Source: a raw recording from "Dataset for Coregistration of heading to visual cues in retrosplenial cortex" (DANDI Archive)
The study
The authors image calcium activity in mouse retrosplenial cortex, in local neurons or in incoming axons, while a motor turns an air-floated circular chamber with visual cues on its wall around a head-fixed, awake mouse. The mouse walks along with the floor, so its heading relative to the cues changed while its head stayed still. They ask how this region aligns the sense of heading with visual landmarks.

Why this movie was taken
It is one recording of many, from a session in which the wall cues were swapped between recordings (here stripes). Female mouse SKKS090 (TITL-GCaMP6s, Slc17a7-Cre) expresses GCaMP6s in excitatory neurons; cell bodies and neuropil brighten when neurons fire. Single two-photon panel (920 nm excitation), 1.82 µm per pixel, 180 frames, about 0.3 s apart, 0 to 53.7 s. The chamber is still from 0 to 3.8 s, then turns at about 20 degrees/s to the end; full turns are completed at 22.1 and 40.0 s. The lighting state is not recorded. The clip is an excerpt, with three raw frames averaged per frame, 2x2 binning, light smoothing and fixed contrast; no motion or bleaching correction. It was not chosen for its content and may be uneventful.

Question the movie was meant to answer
Does the activity of individual neurons or neuropil differ between the still and turning periods, and does it bear any relation to heading across successive turns?

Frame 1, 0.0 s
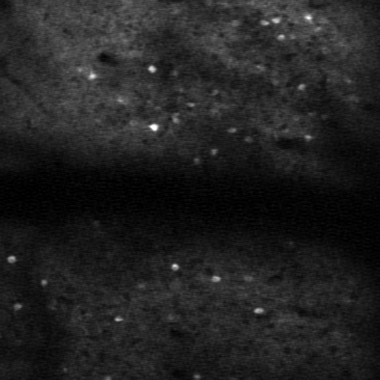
The tissue is retrosplenial cortex of an awake mouse, where excitatory neurons combine visual landmark input with head-direction and self-motion signals. The broad dark band is probably the midline, with the superior sagittal sinus absorbing light above it, so cortex of both hemispheres would lie on either side. Smaller dark gaps within the tissue are probably vessels.

Spikes open voltage-gated calcium channels, and GCaMP6s brightens as it binds the incoming calcium. The sensor rises over a few hundred milliseconds and decays over a second or more, so each transient is a smeared record of a burst. The diffuse glow between somata is neuropil, pooling the dendrites and local axons of many labelled cells. In other work, some retrosplenial neurons fire over a limited range of headings; turning the chamber past its stripes will test whether cells here do so and repeat it each turn. Repeating stripes could make different headings look alike.

For now the chamber is still, so heading is fixed. A sparse set of somata stands out on both sides while most labelled cells merge into dim neuropil, consistent with sparse firing. A single frame cannot separate active neurons from those with high resting calcium or strong expression; the brightest, evenly filled somata could be either.

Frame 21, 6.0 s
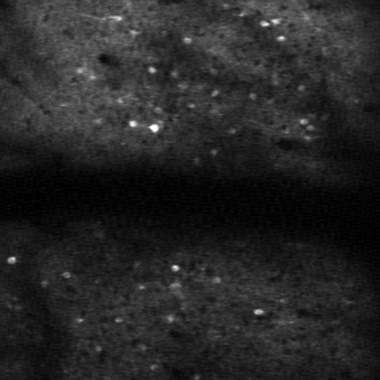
Excitatory neurons in both hemispheres are recruited as the chamber starts to turn, reaching about 40 degrees by 6.0 s. The clearest recruit is a soma beside the brightest, constantly lit cell: dim while still, already rising at 3.9 s, mostly up by 4.2 s and starting to decline by 6.0 s. It rose before heading had changed by more than a few degrees, so rotation onset, acting through visual motion, walking or arousal, explains it more readily than a preferred heading. Other somata join between 4.5 and 6.0 s, along with a thin process near the field's edge, probably a dendrite filled with calcium. Meanwhile several initially bright cells have dimmed, some before rotation, so their decline need not reflect turning.

Neuropil also brightens by about 15% from 4.8 s, equally in both hemispheres, so a broad rise accompanies the exchange among cells. The dark midline brightens in proportion, so part of that rise may be optical. Several somata changed together at 2.4–2.7 s as the tissue jumped by 2–3 µm, so faint changes deserve caution. The constantly lit soma is too bright on this display to show changes of its own.

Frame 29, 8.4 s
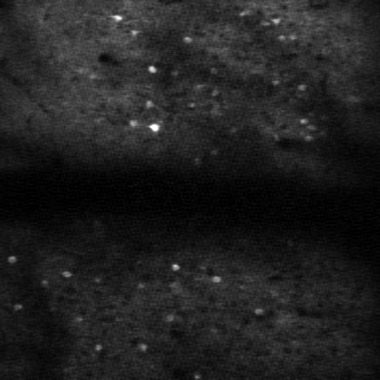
The surge that followed rotation onset is ebbing while a few excitatory neurons newly join, as the first turn goes from about 40 to 90 degrees. The recruit beside the steadily bright soma fades gradually over these 2.4 s. That pace fits calcium clearance and slow GCaMP6s unbinding, so its burst had probably slowed or ended by about 6 s. A soma near this pair, barely visible at 7.2 s, is distinct by 7.5 s, and another farther from the midline brightens over the same period. Across the midline, one neuron brightens from about 7.2 s, while more of its neighbours dim.

Staggered rises and falls in intermingled cells are what different heading preferences would produce, but brief bursts linked to walking or passing stripes would look similar on a single pass. The thin process joins a bright soma, supporting a dendrite. Neuropil drops by about a tenth in both hemispheres between 6.0 and 6.6 s, rather fast for GCaMP6s alone, then drifts back to its still-period level by 8.4 s.

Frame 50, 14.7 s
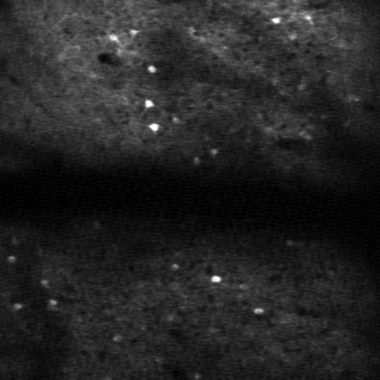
Retrosplenial activity first thins out, then returns abruptly in a different set of cells, as the turn goes from about 90 to 215 degrees. Until about 12.6 s many earlier-active somata fade, including the recruit beside the steadily bright cell, consistent with calcium clearing after bursts end, and neuropil sinks slightly below its still-period level. One neuron across the midline and another far out in the first hemisphere instead strengthen over several seconds, suggesting continued firing.

Between 13.8 and 14.7 s several somata brighten together: the cell near the steady pair, new cells far from the midline, and a few in the other hemisphere, one of which had faded earlier. Neuropil rises by about 10–15% in both hemispheres, and fine processes stand out, mainly in the first. Such synchrony suggests a shared drive, perhaps walking, arousal or a visual edge, more than separate heading preferences. The tissue also moves by about 2 µm at 14.4 s, so a focal shift may sharpen the processes; the steadily bright somata cannot rule this out, because the brightest is already at the limit of the display.

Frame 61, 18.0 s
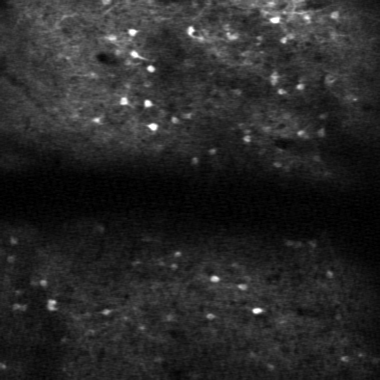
Excitatory neurons in both hemispheres are now recruited in a broad, stepwise wave, as the turn goes from about 215 to 280 degrees. The synchronous event at 14.7 s does not grow directly into this: little is added through 15.9 s, and some of its cells fade. Many somata then appear by 16.2 s. After a partial lull at 17.4 s, many are brighter at 18.0 s, including one near a vessel whose filled process is probably a proximal dendrite. Neuropil rises in the same steps, to about 20% above its still-period level in both hemispheres, while fine processes strengthen mainly in the first.

Near-simultaneous steps in scattered cells again favour a shared input, perhaps a walking bout, arousal or a stripe edge, although tuned cells could be amplified by it. The tissue slides by about 2 µm between 17.4 and 18.0 s, as a bout of movement might produce, and some faint cells dip and recover faster than GCaMP6s usually clears, so brain movement through the focal plane may contribute. Comparison with this heading next turn, near 36 s, will test whether the recruitment repeats.

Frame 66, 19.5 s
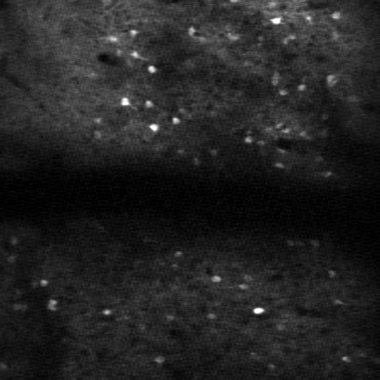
The broad recruitment is breaking up, and a smaller, different set of excitatory neurons is taking over as the turn goes from about 280 to 310 degrees. Many somata lit at 18.0 s dim, fine processes of the first hemisphere fade, and neuropil on both sides falls back close to its still-period level, as expected if a shared drive has eased and calcium is being cleared. Others rise against this trend. One soma toward the midline brightens by 18.6 s and holds, its near neighbours fade, and a ring-like soma far along the same hemisphere and a small cluster beside a vessel strengthen gradually. Across the midline, one new soma persists from about 18.6 s.

Opposite changes in intermingled cells fit heading-selective firing better than the earlier synchronous steps did, but one pass cannot exclude brief visual or walking-related bursts. Some dimming within 0.3 s is too fast for GCaMP6s alone, and the tissue slides back by about 2 µm, so focus probably contributes. The next pass through this heading, near 37–38 s, will test whether these late recruits return.

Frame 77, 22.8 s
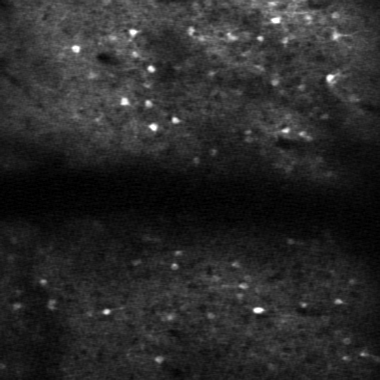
Different excitatory neurons take over gradually as the first turn closes, then many strengthen together just past the starting heading, about 310 degrees to 15 degrees into turn two. Beside a vessel in the first hemisphere, a soma undetectable at 20.1 s appears by 20.7 s, persists and brightens by 22.8 s, suggesting renewed or sustained spiking. Across the midline, one neuron fades over seconds, as calcium clearance would produce, while another emerges by about 21.6 s and holds. These staggered changes could reflect heading preferences.

Between 22.2 and 22.8 s, the ring-like soma noted earlier becomes strongly bright and its processes stand out, another cell farther out shows processes, and neuropil rises by about a quarter in both hemispheres along with scattered somata. That again suggests shared drive from walking, arousal or a stripe, though focus may sharpen the processes. The soma recruited as turning began, at headings within about 15 degrees of the start, stays dim as those headings come round again. Its first response therefore looks tied to rotation onset rather than to heading.

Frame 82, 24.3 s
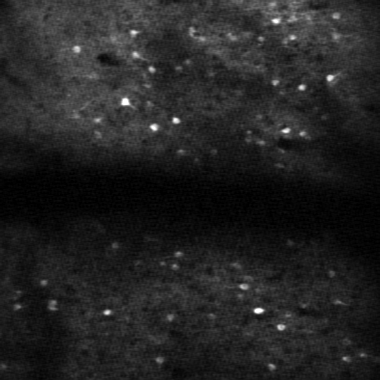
Excitatory neurons keep exchanging activity as the shared drive seen at 22.8 s eases, from about 15 to 45 degrees into turn two. Neuropil in both hemispheres and the processes of the cells far from the midline fade, and several bright somata dim over a second or more, a pace that fits calcium clearance. Others rise through this decline. In the first hemisphere, a faint soma brightens from about 23.4 s and is strong by 24.0 s, while one already-bright neuron strengthens and its proximal dendrite fills as a near neighbour fades. Across the midline, a neuron absent at 22.8 s emerges by 23.4 s and keeps brightening, suggesting continued spiking.

Opposing, gradual changes suit selective input, perhaps heading, though slight tissue shift may reveal some processes. The repeat test goes against heading tuning in the early recruits: the soma bright at 5 s stays dark, and most others that joined between 4 and 6 s, on both sides of the midline, are silent too. The new risers can be tested near 41–42 s.

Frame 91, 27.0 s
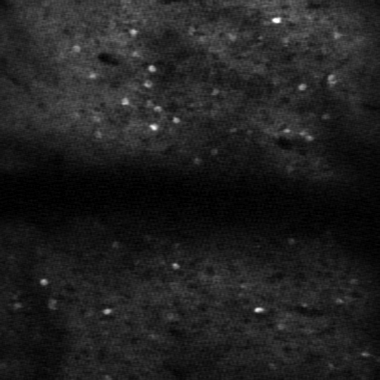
Excitatory neurons are handing activity over again, from about 45 to 98 degrees into turn two, and with cells that were mostly not the ones active at these headings in turn one. In the first hemisphere the brightest triangular soma fades over about 2 s and its dendrite dims, as expected when firing slows and calcium clears. A soma near the steady pair, undetectable until 25.5 s, is faint at 25.8 s and distinct by 26.1 s; in turn one it showed only a weak transient around 5–6 s, at headings below about 45 degrees. Its close neighbour, which rose at 7.5 s, stays dim now although the heading has returned, which weakens the case for heading- or landmark-linked firing in that cell. Two other somata farther from the midline also strengthen.

Across the midline several neurons fade over seconds, while one near the field's edge brightens from about 26.1 s and holds. Opposing changes argue against arousal alone. The dendrite-bearing soma at the first hemisphere's outer side becomes ring-like, so focus probably contributes there. Neuropil shows only a brief, modest rise around 26.4 s.

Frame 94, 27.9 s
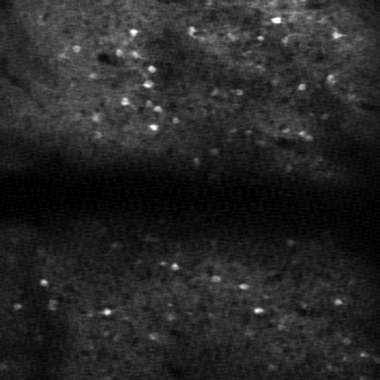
Excitatory neurons in both hemispheres join a new broad recruitment, from about 98 to 116 degrees into turn two. It builds in steps: in the first hemisphere a process-bearing outer soma brightens by 27.3 s, a cell beside a vessel appears by 27.6 s, and by 27.9 s another outer soma and fine processes strengthen. Across the midline, one soma rises by 27.3 s, while two others become distinct mainly at 27.9 s, consistent with bursts starting at slightly different times. Neuropil rises by about a fifth on both sides, and the dark midline brightens in proportion, so part of the general increase may be optical.

At this heading in turn one, near 10 s, activity was thinning. That mismatch argues against heading alone and favours a shared drive such as walking or arousal, perhaps acting on tuned cells. The drive is not uniform: one soma in the central cluster near the midline dims. Most of its drop takes 0.3 s, fast for GCaMP6s, and the tissue shifts slightly, so focus probably contributes there and to the sharper processes.

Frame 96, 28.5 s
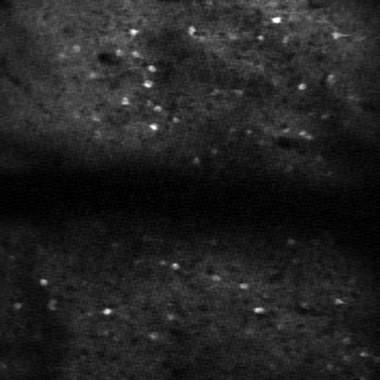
The broad recruitment ends almost as soon as it peaked, with retrosplenial neurons and neuropil in both hemispheres dimming together, from about 116 to 128 degrees into turn two. In the first hemisphere the neuropil glow falls, the ring-shaped soma and the fainter cells nearer the midline fade, and the outer process-bearing soma loses brightness while its process stays clear. Across the midline, two neighbouring bright somata dim and a fainter outer one nearly disappears. No neuron clearly rises against this trend, so this is not a handover between differently tuned cells.

A shared drive has probably eased, but neuropil loses most of its rise in 0.6 s, which is quick for GCaMP6s, since it normally clears calcium over a second or more. The loss is also proportionally the same in bright tissue, vessels and the dark midline. Movement through the focal plane or another optical change therefore probably accounts for part of the 27.9 s surge. The brightest somata in both hemispheres remain lit, making sensor bleaching an unlikely cause.

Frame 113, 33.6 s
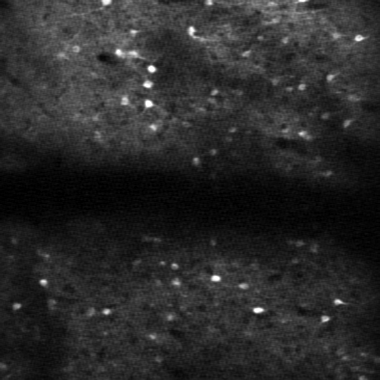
Excitatory neurons hand activity to a new set, then a broader recruitment builds, from about 128 to 230 degrees into turn two. In the first hemisphere's central cluster, a faint soma becomes strong by 30.3 s and stays bright through 33.6 s, implying continued spiking; its close neighbour fades. Across the midline, one soma strengthens between 30.3 and 31.2 s and holds, and another emerges by 30.3 s. Meanwhile one of the brightest outer somata fades over a few seconds, and the long-lit soma beside the cluster, already wavering, declines from about 31 s. These lasting, opposite changes suit selective input, although the tissue drifts slowly back and forth by 1–3 µm.

Neuropil in both hemispheres surges briefly near 30.0 s and, more strongly, by 33.6 s, when several somata and fine processes brighten with it, suggesting shared drive, although focus may contribute. Broad events also occurred in turn one near 215 and 245 degrees, so a landmark-linked drive is possible. The surges near 15 and 116 degrees, however, show that this heading is not required, and walking or arousal remain plausible.

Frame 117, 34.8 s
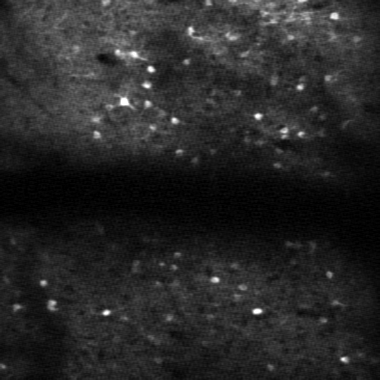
Retrosplenial excitatory neurons are exchanging activity within the broad recruitment, from about 230 to 255 degrees into turn two. In the first hemisphere's central cluster, a moderately bright soma becomes intense by 33.9 s and its proximal dendrites fill, while the bright soma beside it fades over about a second. Nearby neurons join in sequence: one toward the midline from 33.9 s, another by 34.5 s and one farther along mainly at 34.8 s. Across the midline, two distant neurons strengthen from 33.9 s, while a process-bearing soma and its neighbour dim.

These staggered, opposing changes argue against uniform arousal, and most rises persist, as expected with continued spiking. However, the tissue slides by 2–3 µm between 33.6 and 34.2 s, as it did near 18.0 s, so movement may bring some cells in and take others out; one outer soma gives way to a curved process. Turn one also recruited many cells at this heading, around 16–17 s, but the sets overlap only weakly. The present set looks slightly more like the one at 18.3 s, some 40 degrees farther on, which does not favour a drive fixed to heading.

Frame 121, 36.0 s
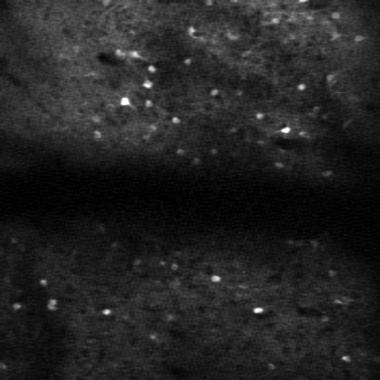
Retrosplenial excitatory neurons pass activity to a few cells as the broad recruitment subsides, from about 255 to 280 degrees into turn two. In the first hemisphere, a soma beside a vessel becomes intense by 35.7 s while its two bright neighbours dim. A soma nearer the centre, barely detectable at first, appears by 35.7 s and strengthens by 36.0 s, consistent with a new burst. Meanwhile an outer bright soma fades over the full 1.2 s, a pace fitting calcium clearance, and the central triangular soma stays bright as its finer dendrites dim. Across the midline, two somata fade and one emerges by 35.7 s.

Far more cells fade than rise, and neuropil falls with them on both sides, so the main event is the end of a shared drive, with selective input likely only in the few risers. The same-heading test is negative for that drive: near 18.0 s the wider population was strengthening, whereas now it is fading. The cell beside the vessel occupies the position of one almost dark at 18.0 s, which brightened from about 300 degrees in turn one. It has therefore become active well earlier in this turn.

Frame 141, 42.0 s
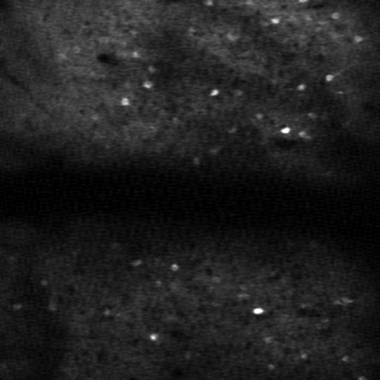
Retrosplenial excitatory neurons fade, surge together at about 37.8 s, then hand activity over as turn two closes and turn three begins, from about 280 to 40 degrees. In the first hemisphere, two somata nearer the midline that had been dimming jump between 37.5 and 38.1 s, stay bright to about 39.6 s, then fade. Neuropil rises by nearly a fifth on both sides, suggesting shared drive, but the tissue also jumps by 3–4 µm, so focus contributes. The triangular soma stays bright until 39.9 s, implying continued spiking, then loses brightness and its dendrite over two seconds, at a pace fitting calcium clearance. Across the midline, one soma brightens by 39.9 s and remains bright while several fade.

At 39.0 s the soma beside the vessel appears split, then recovers, so brain movement probably contributes there. It could also explain the brief dimming of a central soma that is bright again at 41.1 s.

The repeat test weakens simple heading tuning: the triangular soma was strengthening near 24 s, at this heading, whereas now it fades. Of the two somata that jumped near 37.8 s, one was only briefly lit around 18.6 s, some 30 degrees earlier in that turn, and the other was almost dark then.

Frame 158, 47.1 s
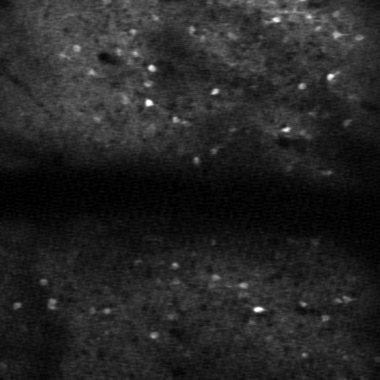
Retrosplenial excitatory neurons hand activity over one by one, then a broader recruitment develops, from about 40 to 142 degrees into turn three. In the first hemisphere's central cluster, a bright soma fades within about two seconds, as expected when firing stops and calcium clears. Its neighbour, undetectable at 42.0 s, is faint through 43.8 s, jumps by 44.4 s and is stronger still at 47.1 s, implying a burst followed by renewed or continued spiking. A cell above it, farther from the midline, climbs gradually to become intense.

By 47.1 s, somata in both hemispheres, including a small group across the midline, brighten with neuropil and fine outer processes. This again suggests shared drive, probably walking or arousal, although focus may sharpen the processes.

The 44.4 s jump, near 88 degrees, occurs in the cell that rose at 7.5 s, at about 70 degrees, but this cell stayed dim at those headings in turn two and was bright at several others. That is not the consistency heading tuning requires. The broad event has a rough counterpart at 116 degrees in turn two, yet the two involve largely different cells and turn one thinned here, so heading does not explain it.

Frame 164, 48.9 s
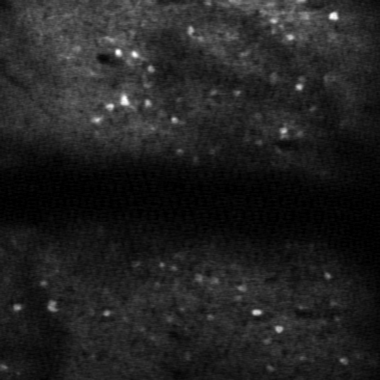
Either retrosplenial activity is changing hands or brain tissue is drifting through the focal plane, from about 142 to 178 degrees into turn three. In the first hemisphere's central cluster, two intense somata fade over about 1.5 s, as calcium clearance would produce. A neighbouring triangular soma, faint at 47.1 s, strengthens steadily and is intense by 48.9 s, suggesting a burst. Nearby cells rise from 47.4 to 48.3 s, including a pair beside a vessel. One outer soma strengthens from about 47.7 s, and one across the midline by 48.6 s.

Heading-selective input could cause this, and a central soma rose near a similar heading around 30 s, but here the corresponding soma is one of those fading. Somata are exchanged across both hemispheres while fine processes and a thin vessel blur, and the tissue on both sides slides by several micrometres from 48.3 s, so focal drift is probably a substantial contributor. Such drift can imitate gradual, opposing changes. Even so, the triangular soma and some of its neighbours begin brightening before the largest displacement, so real bursts probably occur as well.

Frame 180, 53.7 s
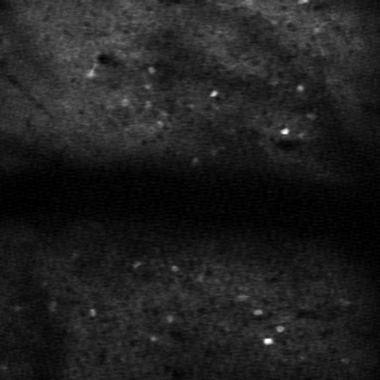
Fewer excitatory neurons remain bright as turn three goes from about 178 to 275 degrees, though part of the loss is tissue that has left focus. The pair beside the vessel fades by 50.4 s and the triangular soma, after peaking near 49.5 s, declines over about four seconds, compatible with firing tapering off as calcium clears. Against this, a central soma brightens from 49.8 s and is intense from 51.0 s, as is one beside another vessel, suggesting sustained spiking; a soma with a filled process emerges by 51.3 s, where a bright soma stood at 0 s. Across the midline, a soma strengthens abruptly at 49.8 s and holds while several fade.

Both earlier turns brought broad recruitment within these headings, but here the population thins and neuropil shows only a brief rise near 51 s. That gives no support to a landmark-linked broad drive. The somatic comparison is weak, however: although a thin vessel looks sharper than at 48.9 s, the unlabelled texture of the tissue has not returned to its earlier pattern, and by 53.7 s it differs more from the previous turns than at any earlier time. Cells active then may simply lie outside the plane, and heading tuning remains unestablished.

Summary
Retrosplenial excitatory neurons combine visual landmarks with heading and self-motion signals, and GCaMP6s reports their spiking as slow calcium transients. While the chamber was still (0–3.8 s), about 40 somata stood out across both hemispheres. About two dozen brightened within 2.5 s of turning onset, then mostly faded by 15 s. From 14.4 s a largely different population took over. Activity passed between intermingled neurons, many rising or fading over seconds, as sustained spiking and calcium clearance would produce. Broader recruitments came near 14.7, 16–18.6, 22.8, 27.9, 30, 33.6–34.5, 37.8 and 47–48 s, with neuropil rising by roughly 10–35% on both sides. They followed no single heading, so walking or arousal probably contributed. By 53.7 s few cells were bright, although the chamber was still turning.

Two things limit this reading. The neuropil swings are partly too fast for GCaMP6s and also brighten the dark midline, so some are optical. The tissue moved by 2–5 µm near 2.7, 18, 34, 37.8 and 48–49 s, and after about 49 s it did not return to the earlier plane.

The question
More somata were lit on average while turning than while still (about 56 against 40). A star-cue recording of this mouse shows a smaller increase, another of its recordings a decrease, and one from another mouse almost no change, so no consistent still–turning difference is established.

No reliable relation to heading appears. Of 24 somata recruited just after turning began, 20 stayed well below their first response at those headings in both later turns. Across the population, activity one full turn later was no more alike than at many other offsets; turns two and three matched best about 14 s apart, not 18 s. One soma in 199 repeated its profile across all three turns, where chance predicts one or two. About 10% of retrosplenial neurons were head-direction cells in freely moving mice (PMC8823706), so cleanly tuned cells at that rate should have been noticeable. A few noisy or repeating-stripe responses could still be missed, especially because focus was lost late in turn three. Neuropil tracks the surges, not heading.

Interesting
1. Rotation onset may matter more than heading. One soma rose before the chamber had turned more than a few degrees, and most cells that joined it stayed silent at those headings later. The head was still, so vestibular input, on which retrosplenial angular-velocity coding depends (PMC8823706), was absent; visual motion, walking or arousal remain. Confidence is moderate. Starting rotation repeatedly from different headings, with floor movement and pupil recorded, would decide.

2. Overlapping groups of somata brighten near 18, 34, 38 and 49 s, at four different headings, each time as the tissue slides sideways by about 2 µm. Walking or posture could drive both neurons and brain movement, or movement could bring the cells into focus. Somata about 10 µm across change little over a few micrometres of depth (PMC7318612), which favours activity, but confidence is low. An activity-independent structural marker would separate these.

3. The soma lit from 0 to about 23 s fades almost completely by 38 s, mostly while surrounding tissue stays in the same plane. In the star-cue recording of this mouse, a soma at the matching position is dim for most of 36 s, then brightens and stays bright for the last 10 s. It therefore seems to switch between long active and quiet periods rather than simply expressing more sensor. Confidence is moderate; longer recordings could show what starts and ends these periods.

